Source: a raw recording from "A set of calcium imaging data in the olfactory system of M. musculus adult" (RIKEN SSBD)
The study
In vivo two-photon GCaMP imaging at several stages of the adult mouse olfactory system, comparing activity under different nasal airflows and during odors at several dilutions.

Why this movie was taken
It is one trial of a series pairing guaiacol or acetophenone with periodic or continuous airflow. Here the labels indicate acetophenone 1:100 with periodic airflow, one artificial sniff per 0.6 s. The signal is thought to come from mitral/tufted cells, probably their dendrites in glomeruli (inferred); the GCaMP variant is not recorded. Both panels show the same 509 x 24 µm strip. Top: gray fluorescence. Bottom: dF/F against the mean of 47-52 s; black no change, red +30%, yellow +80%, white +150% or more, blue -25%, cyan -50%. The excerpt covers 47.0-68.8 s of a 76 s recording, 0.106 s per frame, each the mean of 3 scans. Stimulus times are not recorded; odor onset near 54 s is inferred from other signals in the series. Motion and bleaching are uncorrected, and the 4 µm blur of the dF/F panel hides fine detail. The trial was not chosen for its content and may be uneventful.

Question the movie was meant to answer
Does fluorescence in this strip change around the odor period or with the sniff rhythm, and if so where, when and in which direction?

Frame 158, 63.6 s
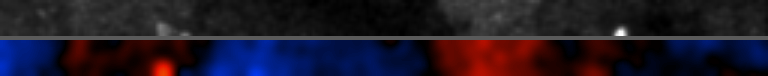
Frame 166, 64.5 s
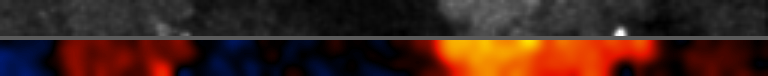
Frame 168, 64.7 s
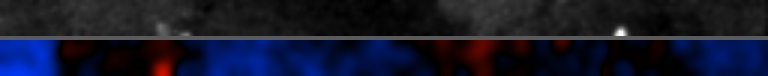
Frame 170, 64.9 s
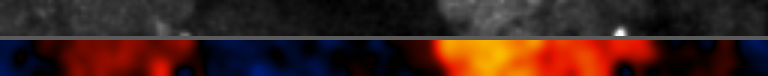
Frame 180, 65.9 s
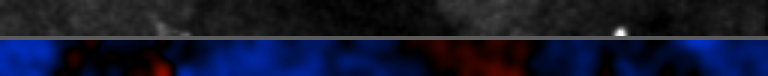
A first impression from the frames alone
Neighbouring glomeruli take opposite courses after odor that their odor response size does not predict. Seen: at 61.9-63.7 s, near the pulse peak, the glomerulus with the juxtaglomerular body is about 15-25% above its mean and the strong patch is climbing, while the glomerulus between them (strongest during odor) and the outermost neuropil stay below their means, with sharp borders. By 65.0-66.3 s both depressed regions reach or exceed their means at peaks, while the patch is at its highest. The body-holding glomerulus also neared or exceeded 100% during odor yet is not depressed, so activity-dependent adaptation alone does not explain the pattern. Lateral inhibition from the patch is also weakened, because the depressed regions recover as the patch reaches its maximum. Inference: each glomerulus has its own after-effect, perhaps from receptor type or local interneurons, with recovery over about 4-5 s.

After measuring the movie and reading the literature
One glomerulus: opposite after-effects following two odors
At one site in a mouse's olfactory bulb, neighbouring odor-processing units moved in opposite directions for seconds after an odor ended: some fell below their resting level, one patch responded 1.6 to 2.1 times as strongly to each puff of plain air, and another unit ended above rest after one odor and below rest after the other.

Mitral and tufted cells carry odor signals out of the bulb, and their dendrites fill glomeruli. This strip crosses about five glomeruli (cell type inferred) during artificial sniffs. The question was whether neighbours take opposite courses once the odor ends, and whether response size explains it.

Limits first. Odor is confounded with a tenfold dilution difference; acetophenone was seen only with periodic flow; there is no flow record, blank or input imaging. The causes below are untested.

The opposite courses are real. Two seconds after acetophenone, the body-holding glomerulus (B) is above its pre-odor level, its strongly driven neighbour (C) and the outer neuropil (A) are below, and the patch climbs: +2.0, -1.9, -2.6, +5.4 display units against a window SD of 0.12-0.21. Trial 108 gives +3.4, -2.0, -2.6, +5.9. Signs survive motion correction, and bleaching cannot give opposite signs. The movies are excerpts with three scans averaged per frame (five or six frames per sniff) and blurred, so swings are blunted, but alike before and after; a sine fit gives the same gain as peak-to-trough.

The other trials, at the same site, change the interpretation. B is depressed in 4 of 4 guaiacol trials, raised in 2 of 2 acetophenone trials, and strongly odor-driven in all six. Its after-effect is not a fixed property of its receptor; it follows odor or dilution. In guaiacol trials larger odor responses go with lower after-levels (Spearman -0.79 to -0.89, seven regions), against the title's claim; in acetophenone the relation is weaker (-0.43).

The patch's swing per sniff rises from 6.6 to 13.9 in 107, 7.5 to 15.1 in 108, and 10.4 to 16.6-18.2 after guaiacol: 4 of 4 periodic trials, 0 of 2 continuous. C's swing meanwhile shrinks to a quarter or a third. Since B, C and D stay depressed when the patch is not enhanced, the patch cannot be what depresses them in that condition.

My reading: depression after strong drive, plus a positive after-effect set by the glomerulus-odor pair in B and expressed through airflow in the patch. Residual acetophenone is a serious alternative for B, though B dips before rising. Changed flow, disinhibition and reset habituation remain open for the patch. A's drop under continuous flow is not secure: it shrinks on motion correction and did not recover in 110.

The likely source paper could not be read. Odor-specific, inverted after-activity is already reported in mouse glomeruli (PMC13066794). Left as new is an odor-excited patch that afterwards responds more to plain sniffs. With two trials per condition at one site, it is a lead rather than a result.

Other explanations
(a) Residual acetophenone (1:100, ten times stronger) keeps B mildly active above its depression. For: the stronger dose, tonic rise. Against: B dips before rising and its sniff swing does not grow, though a depressed airflow response plus residual odor could give the same swing. About 0.35 for B. Residual odor for the patch: its swing is sustained or grows to the end and also follows dilute guaiacol; nothing under continuous flow. About 0.15.
(b) Stronger delivered airflow after odor-valve closure. Against: swing in A and C falls in the same sniffs and G's fitted swing is unchanged. Flow not recorded. About 0.15.
(c) Lateral inhibition of its neighbours by the patch: under continuous flow the patch is itself below or at baseline while B, C, D are still depressed, so it is not needed after guaiacol; untested after acetophenone. About 0.1.
(d) Patch released from inhibition by depressed neighbours: fits the early timing; against, the patch stays enhanced after C recovers in acetophenone trials. About 0.25.
(e) Pre-odor patch response was habituated by earlier periodic airflow and reset by odor: cannot be tested before 47 s. About 0.25.
(f) Motion, focus or bleaching: signs survive motion correction and differ across sharp borders. Below 0.05 for B, C and patch; about 0.3 for A under continuous flow, where it halves on correction in part and does not recover in 110.
Probabilities are not exclusive.

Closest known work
Nearest: PMC13066794 (opened): two-photon imaging of mitral/tufted dendrites in awake Thy1-GCaMP6f mice, acetophenone included; after-odor patterns anticorrelate with odor patterns, persist for seconds and carry odor identity. Same: odor-specific after-effects lasting seconds, strongly driven glomeruli depressed. Left as new here: B and the patch were excited during odor and also above baseline after it, not inverted; the patch's gain for plain sniffs; its dependence on pulsed airflow. The passages read show no airflow comparison; figures were not seen and individual glomeruli there could behave likewise.
PMC13116878 (opened): baseline glomerular activity depends on nasal airflow; no odor after-effect on sniff gain in passages read. PMC8059884 (opened): one glomerulus differs in time course between odors, with slow return after offset; glutamate input, no post-odor sniff gain seen. PMC6397952 (opened): units responding to concentration decrements. PMC5719977 (opened): adaptation to background odor; no after-effect in passages. PMC4585128 and PMC8474650 (abstracts only): habituation from periphery or bulb.

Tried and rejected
First registration failed on an unsupported argument; redone by landmark correlation. Spill from the juxtaglomerular body into B rejected: halves B1 and B2 agree and time course differs. One common bleaching or after-effect course rejected. Motion as the cause rejected by blockwise correction. Neighbour suppression by the patch rejected for guaiacol continuous flow. Initial peak and within-odor decline gave no relation consistent across trials, though initial peak correlated negatively with the absolute after-level in guaiacol trials (-0.75 to -0.93). Last literature query refused, limit reached. Could not be run: odor-matched dilution, blank trial, flow record, time before 47 s, axon imaging, acetophenone with continuous flow (file not offered).

